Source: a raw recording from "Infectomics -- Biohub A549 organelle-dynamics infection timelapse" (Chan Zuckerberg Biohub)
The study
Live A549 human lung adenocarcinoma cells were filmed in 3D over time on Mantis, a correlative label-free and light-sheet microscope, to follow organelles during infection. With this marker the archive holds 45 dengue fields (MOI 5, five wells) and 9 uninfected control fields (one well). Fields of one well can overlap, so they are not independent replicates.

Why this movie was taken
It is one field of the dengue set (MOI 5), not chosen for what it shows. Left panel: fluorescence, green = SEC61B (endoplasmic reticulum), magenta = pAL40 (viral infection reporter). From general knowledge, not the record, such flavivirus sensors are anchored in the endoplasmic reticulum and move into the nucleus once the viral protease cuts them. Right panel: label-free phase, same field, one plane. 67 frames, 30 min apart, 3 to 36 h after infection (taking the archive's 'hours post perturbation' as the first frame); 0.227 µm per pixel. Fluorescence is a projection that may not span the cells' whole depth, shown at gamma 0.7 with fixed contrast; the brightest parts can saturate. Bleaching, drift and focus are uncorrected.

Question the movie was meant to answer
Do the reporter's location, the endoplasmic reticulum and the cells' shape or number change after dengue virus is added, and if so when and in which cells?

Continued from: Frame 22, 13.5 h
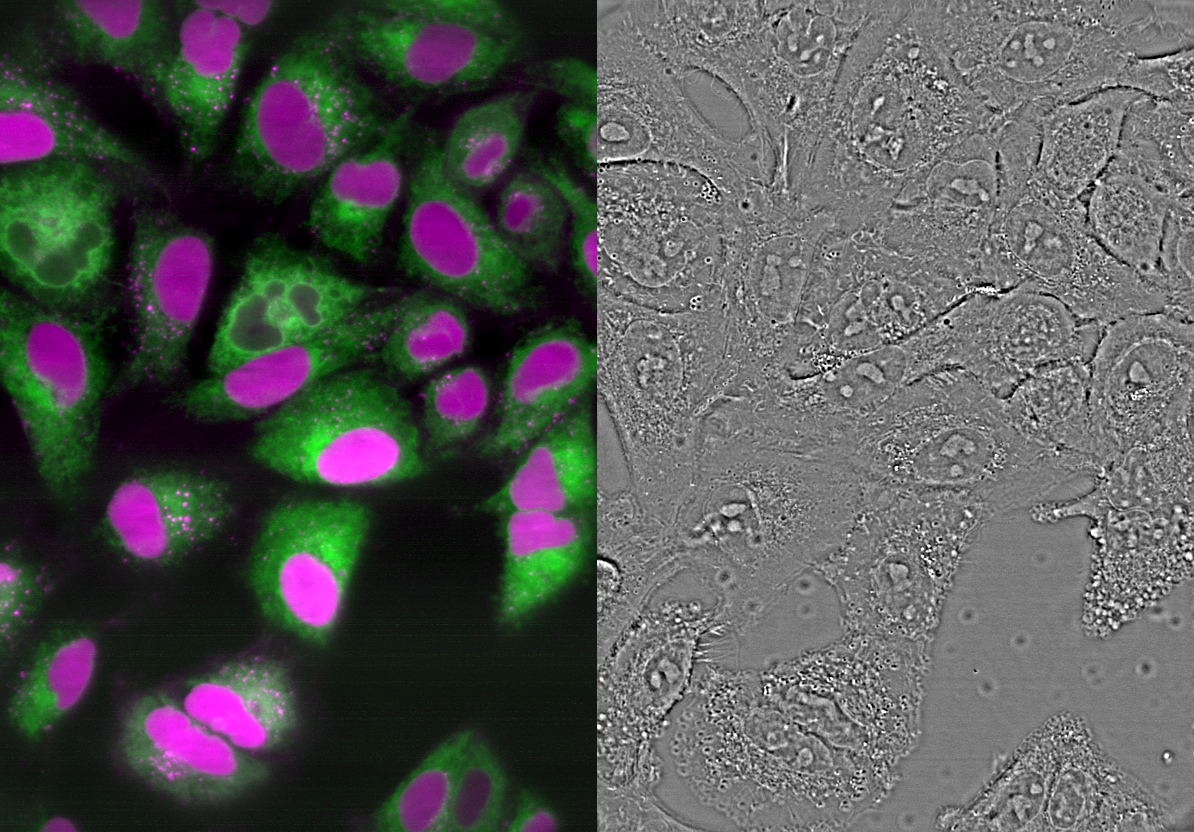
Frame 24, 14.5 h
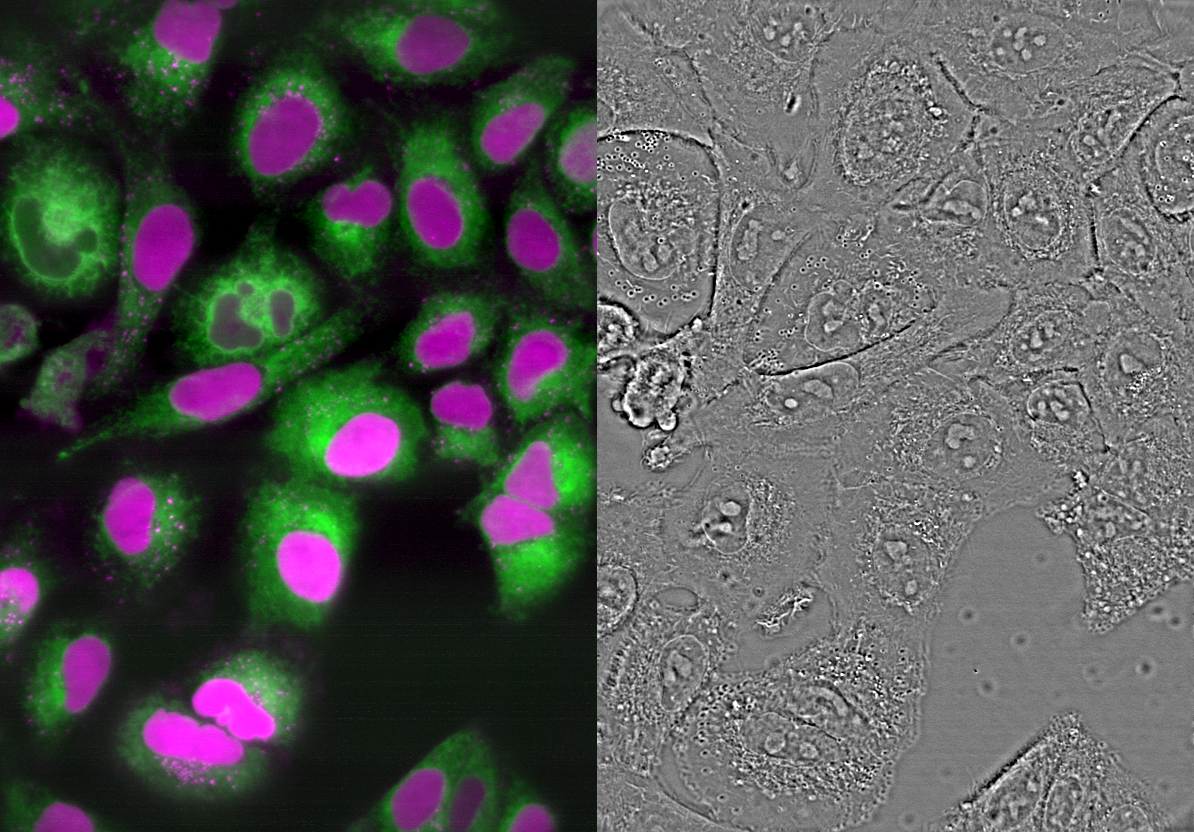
The triangular left-hand cell, which already has apparent cleavage, probably enters and passes through mitosis without fully rounding up. At 13.5 h it is spread, with a reporter-filled nucleus. By 14.0 h that filling is gone, reporter is diffuse through a still-angular body, and ER surrounds and crosses the former nuclear area, as expected once the nuclear envelope breaks down. By 14.5 h its place holds two small, blebbing, high-contrast bodies still enclosing SEC61B-labelled ER. Blebbing is common during cytokinesis, so this fits a dividing cell. Apoptosis would also give blebbed bodies, and reporter has not yet clearly refilled either nucleus, so the call stays provisional.

The four daughters from the two recent divisions re-spread, their nuclei enlarging and staying reporter-filled, so cells with apparent cleavage complete mitotic exit. The bottom daughters' nuclei remain very bright.

The central multilobed cell is now switching as well: its lobes gain reporter until they match the surrounding ER, while they reshape around an ER-rich centre. This late rise in a low-expressing cell fits a small cleaved pool. Its left counterpart stays dark. Cells across the field keep a spread ER.

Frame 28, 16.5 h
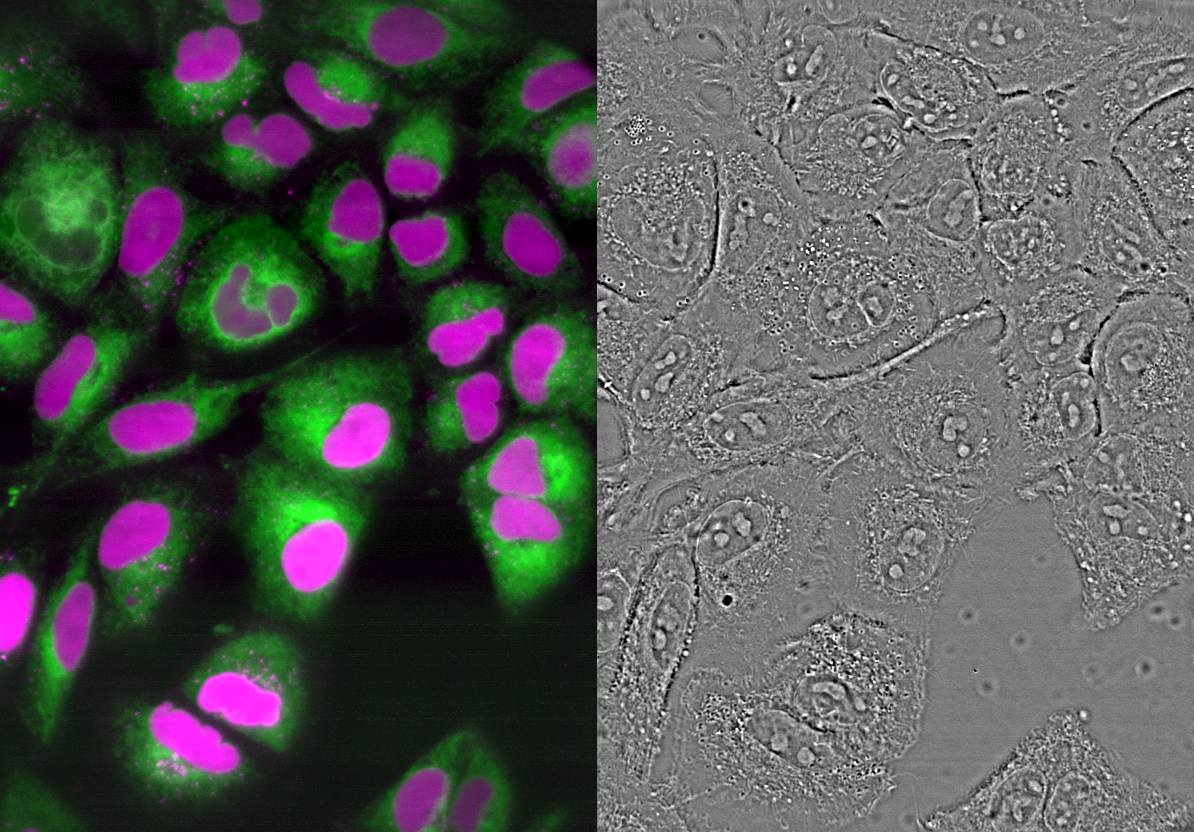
Division continues among switched cells. The triangular left-hand cell completes its division: by 15.0 h two attached cells with reporter-filled nuclei occupy the sites of the blebbed bodies and then spread, so the blebbing belonged to cytokinesis.

Two more cells with reporter-filled nuclei divide. The upper-central cell releases reporter around a dark chromosome area at 15.0 h and is two cells by 15.5 h. The cell to its lower right is still in interphase at 15.5 h, shows a metaphase-like plate at 16.0 h and is two cells by 16.5 h. The first pair's nuclei quickly enlarge and refill, one becoming lobed, which again suggests an importable reporter pool.

The central multilobed cell keeps gaining nuclear reporter: its lobes rise about 1.6-fold from 14.5 h, to roughly twice the signal of its ER, while its cytoplasm stays SEC61B-dominated. A small cleaved pool would explain this, so its low expression no longer makes it wholly uninformative; its left counterpart stays dark.

The two undivided leaders keep bright nuclei and a spread ER, so infection, if read correctly, isn't yet visibly toxic.

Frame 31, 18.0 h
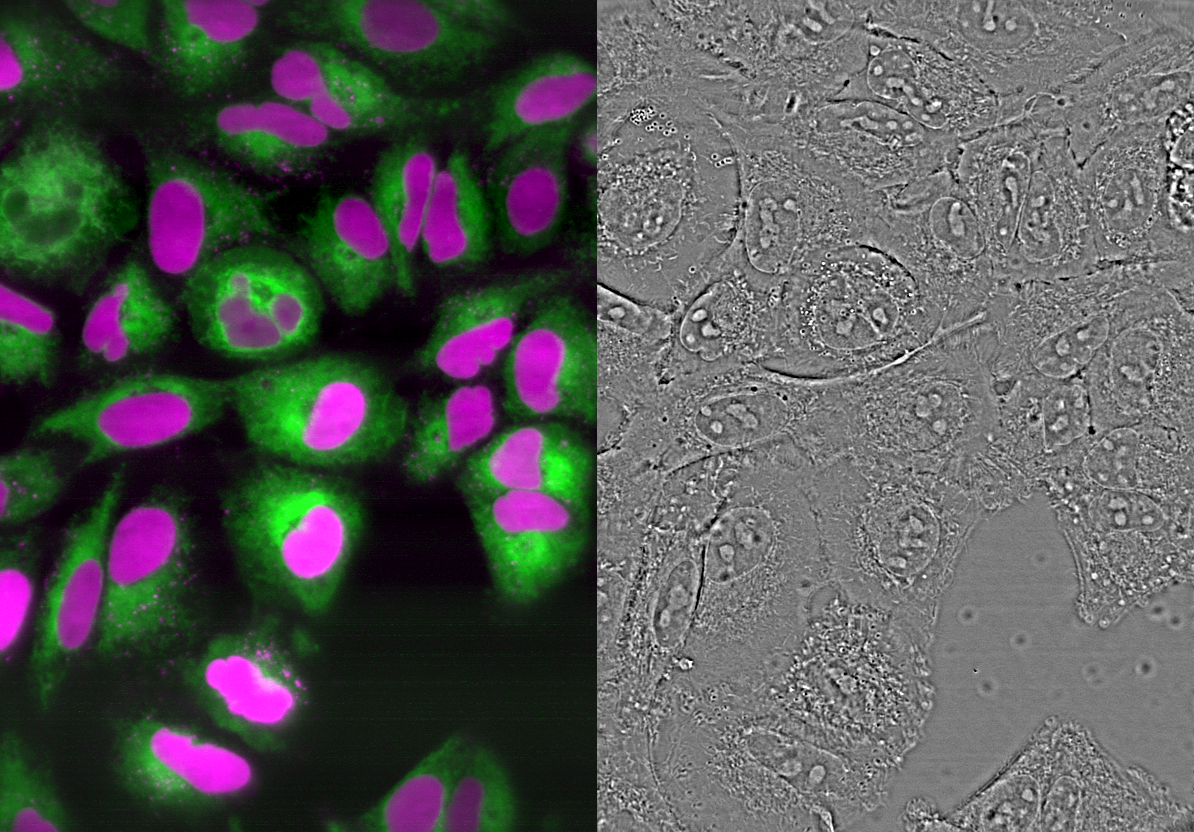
The clearest new change is in the ER: SEC61B is gathering beside reporter-filled nuclei. In the lower of the two undivided leaders, a broad bright zone tightens by 17.5 h into a crescent, and by 18.0 h the nucleus is indented around it. The upper leader builds a similar patch against a flattened nuclear side. In other work, dengue and Zika gather replication membranes near the nucleus and can dent it. Uninfected control cells in this dataset, however, also show bright juxtanuclear ER set into kidney-shaped nuclei, so this arrangement is no sign of infection by itself; ordinary polarity around the centrosome would suffice. The left-hand cell's nucleus also notches as that cell contracts.

The upper bottom daughter shows a stronger version: its outer ER signal fades, the remaining bright ER sits in the nuclear notch, and phase shows a coarsely granular body.

Division continues. The right-edge cell rounds by 17.0 h as its reporter dims, and by 18.0 h phase suggests two bodies, though the frame edge cuts them. The 16.5 h daughters re-spread with elongated, reporter-filled nuclei. The central multilobed cell rounds slightly but keeps its lobes; its left counterpart stays dark.

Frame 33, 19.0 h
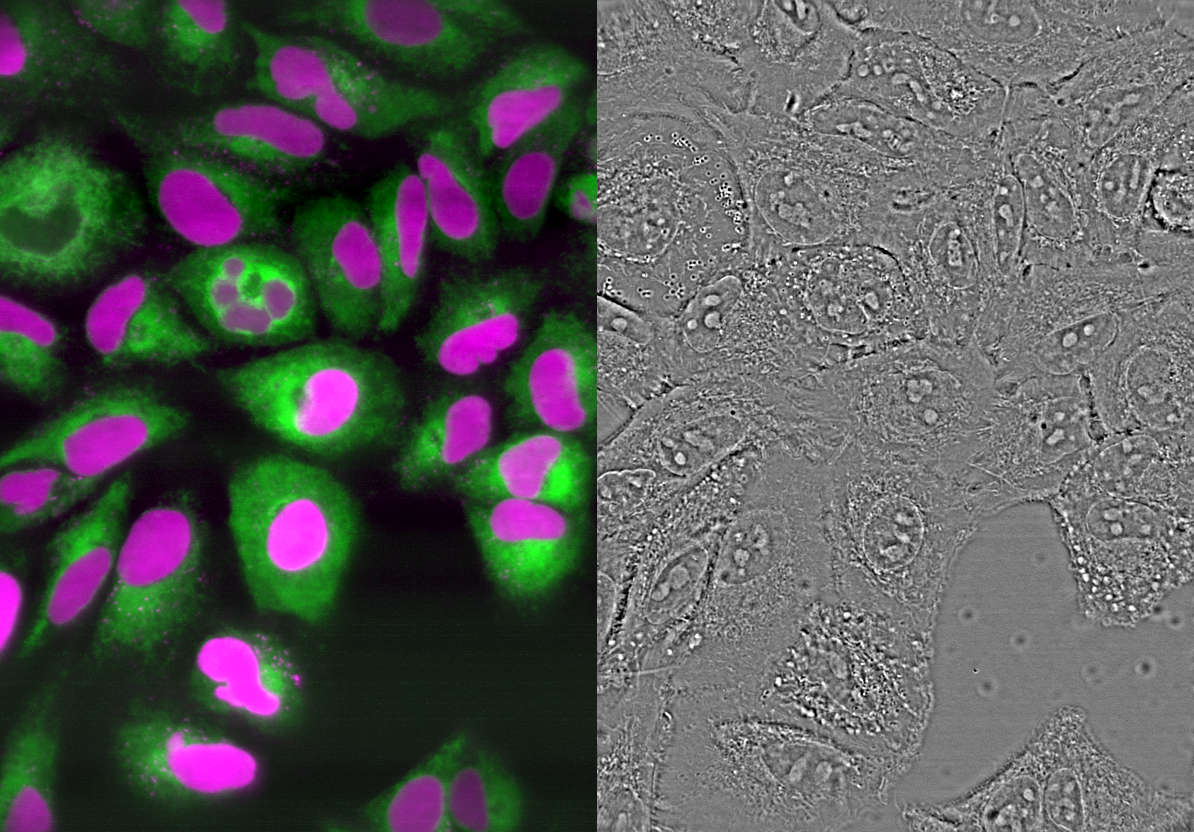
The ER crescent in the lower undivided leader proves reversible. It shrinks to a narrow band by 18.5 h and is gone by 19.0 h, when SEC61B is nearly even through the cell and the nucleus has sprung back to a smooth oval, still reporter-filled. A fixed replication compartment should not vanish within an hour, so transient ER clustering, probably around the centrosome, fits better. The left-hand cell's nuclear notch also smooths, probably as the cell re-spreads.

Elsewhere the ER pattern persists. The upper leader keeps its patch against an indented nucleus, as does the upper cell of the right-hand pair, which are the right-hand leader's daughters. The upper bottom daughter's nucleus becomes more deeply notched and its body more coarsely granular, while phase-bright, droplet-like bodies accumulate in the lower cell of the right-hand pair. These could be vacuoles or lipid droplets, from infection or stress.

The central multilobed cell's lobes now ring its ER-rich centre. Its left counterpart remains reporter-poor, and no cell clearly dies.

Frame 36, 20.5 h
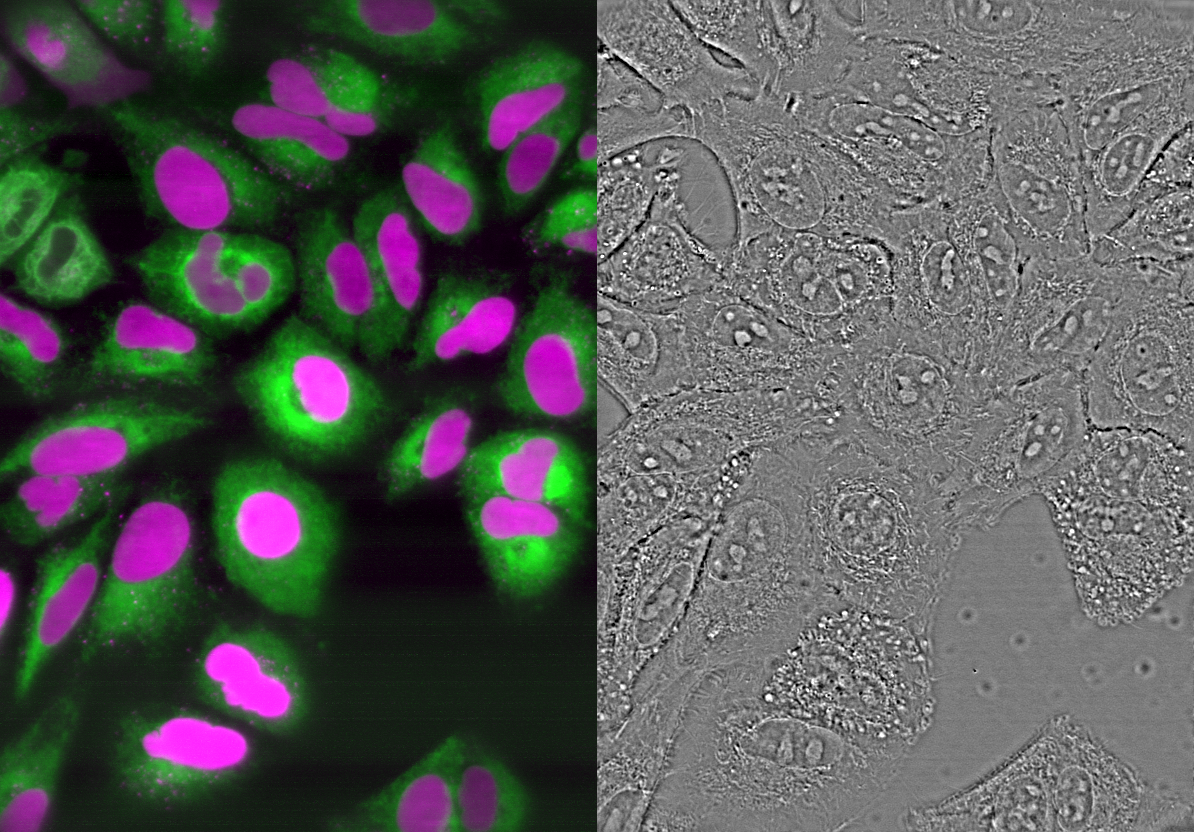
The reporter-poor left-hand cell divides, showing that its abnormal nucleus has not stopped it cycling. It is flat with a dark nucleus at 19.5 h, a ball on retraction fibres with its nuclear outline lost at 20.0 h, and two cells by 20.5 h, each with SEC61B outlining a new, dark nucleus. Mitosis would have let any soluble reporter refill those nuclei, so little cleaved pool exists; low reporter expression explains this as well as absent infection. At the upper-left edge, a cell with reporter spread through its body at 20.0 h has a small reporter-filled nucleus at 20.5 h, probably mitotic exit.

The central multilobed cell's lobes come to form a C-shaped nucleus plus one separate lobe, by fusion or by overlap in projection.

The upper leader's juxtanuclear ER patch broadens and persists, unlike the lower leader's transient crescent. Coarse phase-bright bodies now fill both cells of the right-hand pair and persist in the upper bottom daughter, suggesting progressive vacuolation or lipid accumulation. These cells stay attached.

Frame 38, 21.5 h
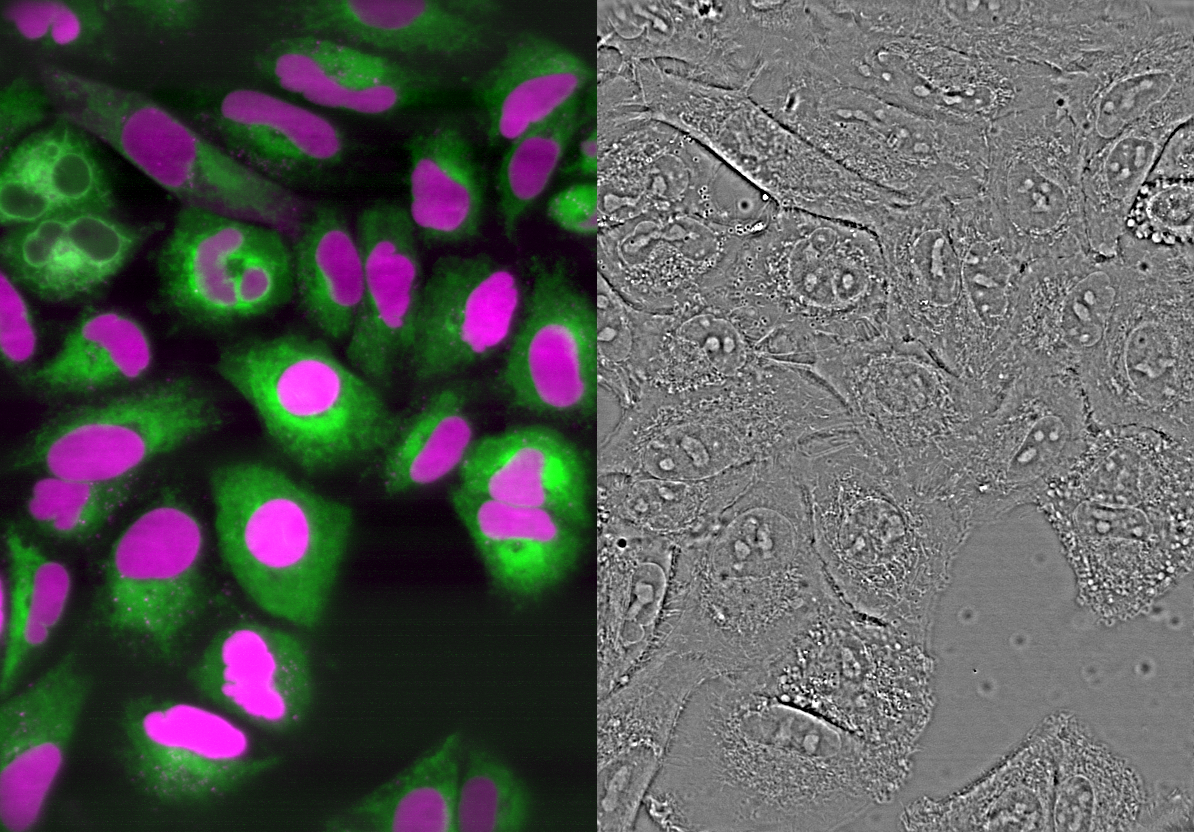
The reporter-poor daughters on the left re-form multilobed nuclei. As they spread, each compact nucleus expands, and by 21.5 h SEC61B outlines two or more rounded lobes per cell, so the abnormal nuclear architecture recurs after division, perhaps through faulty chromosome segregation. The lobes stay dark, again arguing against an appreciable cleaved reporter pool.

The large cell above the central multilobed cell abruptly loses reporter confinement. Its oval nucleus is bright at 21.0 h, but by 21.5 h it is dimmer while reporter fills the narrowed body, and phase no longer shows distinct nucleoli. Prophase with an increasingly leaky nuclear envelope fits best; nuclear rupture or early death remains possible. At the upper-left edge, the refilled nucleus supports mitotic exit.

The upper leader's nucleus loses its indentation and becomes rounder, although ER remains concentrated beside it. This deformation is therefore also reversible, weakening the case for a rigid replication compartment. The upper bottom daughter and right-hand pair remain granular, attached and strongly nuclear.

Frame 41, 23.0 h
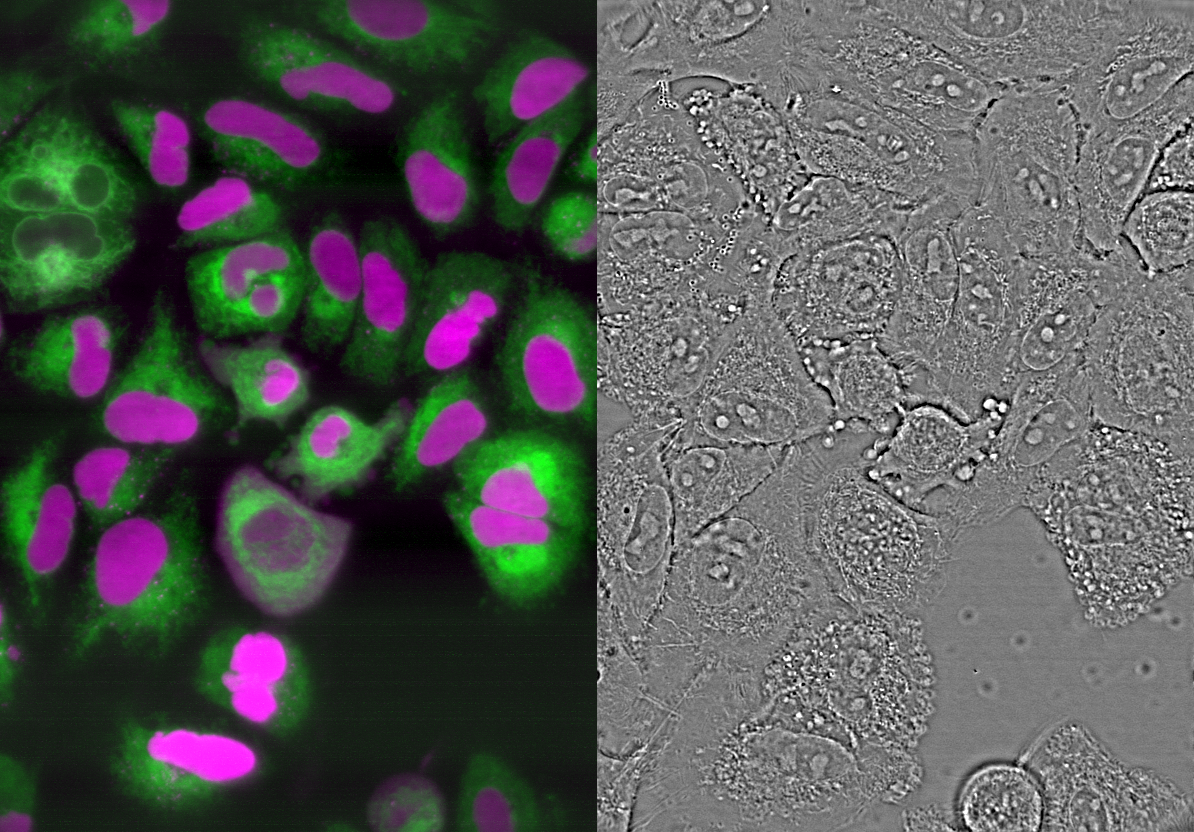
All the original leaders have now entered mitosis, so long-standing apparent infection still doesn't stop the cycle. The upper leader keeps a bright nucleus at 22.0 h, floods its still-angular body with reporter by 22.5 h, and by 23.0 h is two blebbing cells with small, refilling nuclei, repeating the triangular cell's sequence at 14.0 to 15.0 h. The lower leader loses reporter confinement between 22.5 and 23.0 h, its nuclear area darker and ringed by ER. Nuclear-envelope breakdown fits best, though it is still flat and early death isn't excluded.

The cell that leaked reporter at 21.5 h is a ball at 22.0 h and two cells by 22.5 h, confirming prophase. A bottom-edge cell rounds by 22.5 h and stays so, probably in mitosis.

The lower leader's nuclear crescent had gone about four hours before this mitosis, so the ER clustering was not simply preparation for division. Since uninfected cells show such clusters too, ordinary interphase organization is the simplest reading. The right-hand pair and upper bottom daughter stay coarsely granular and undivided, and the left multilobed cells' nuclei stay dark.

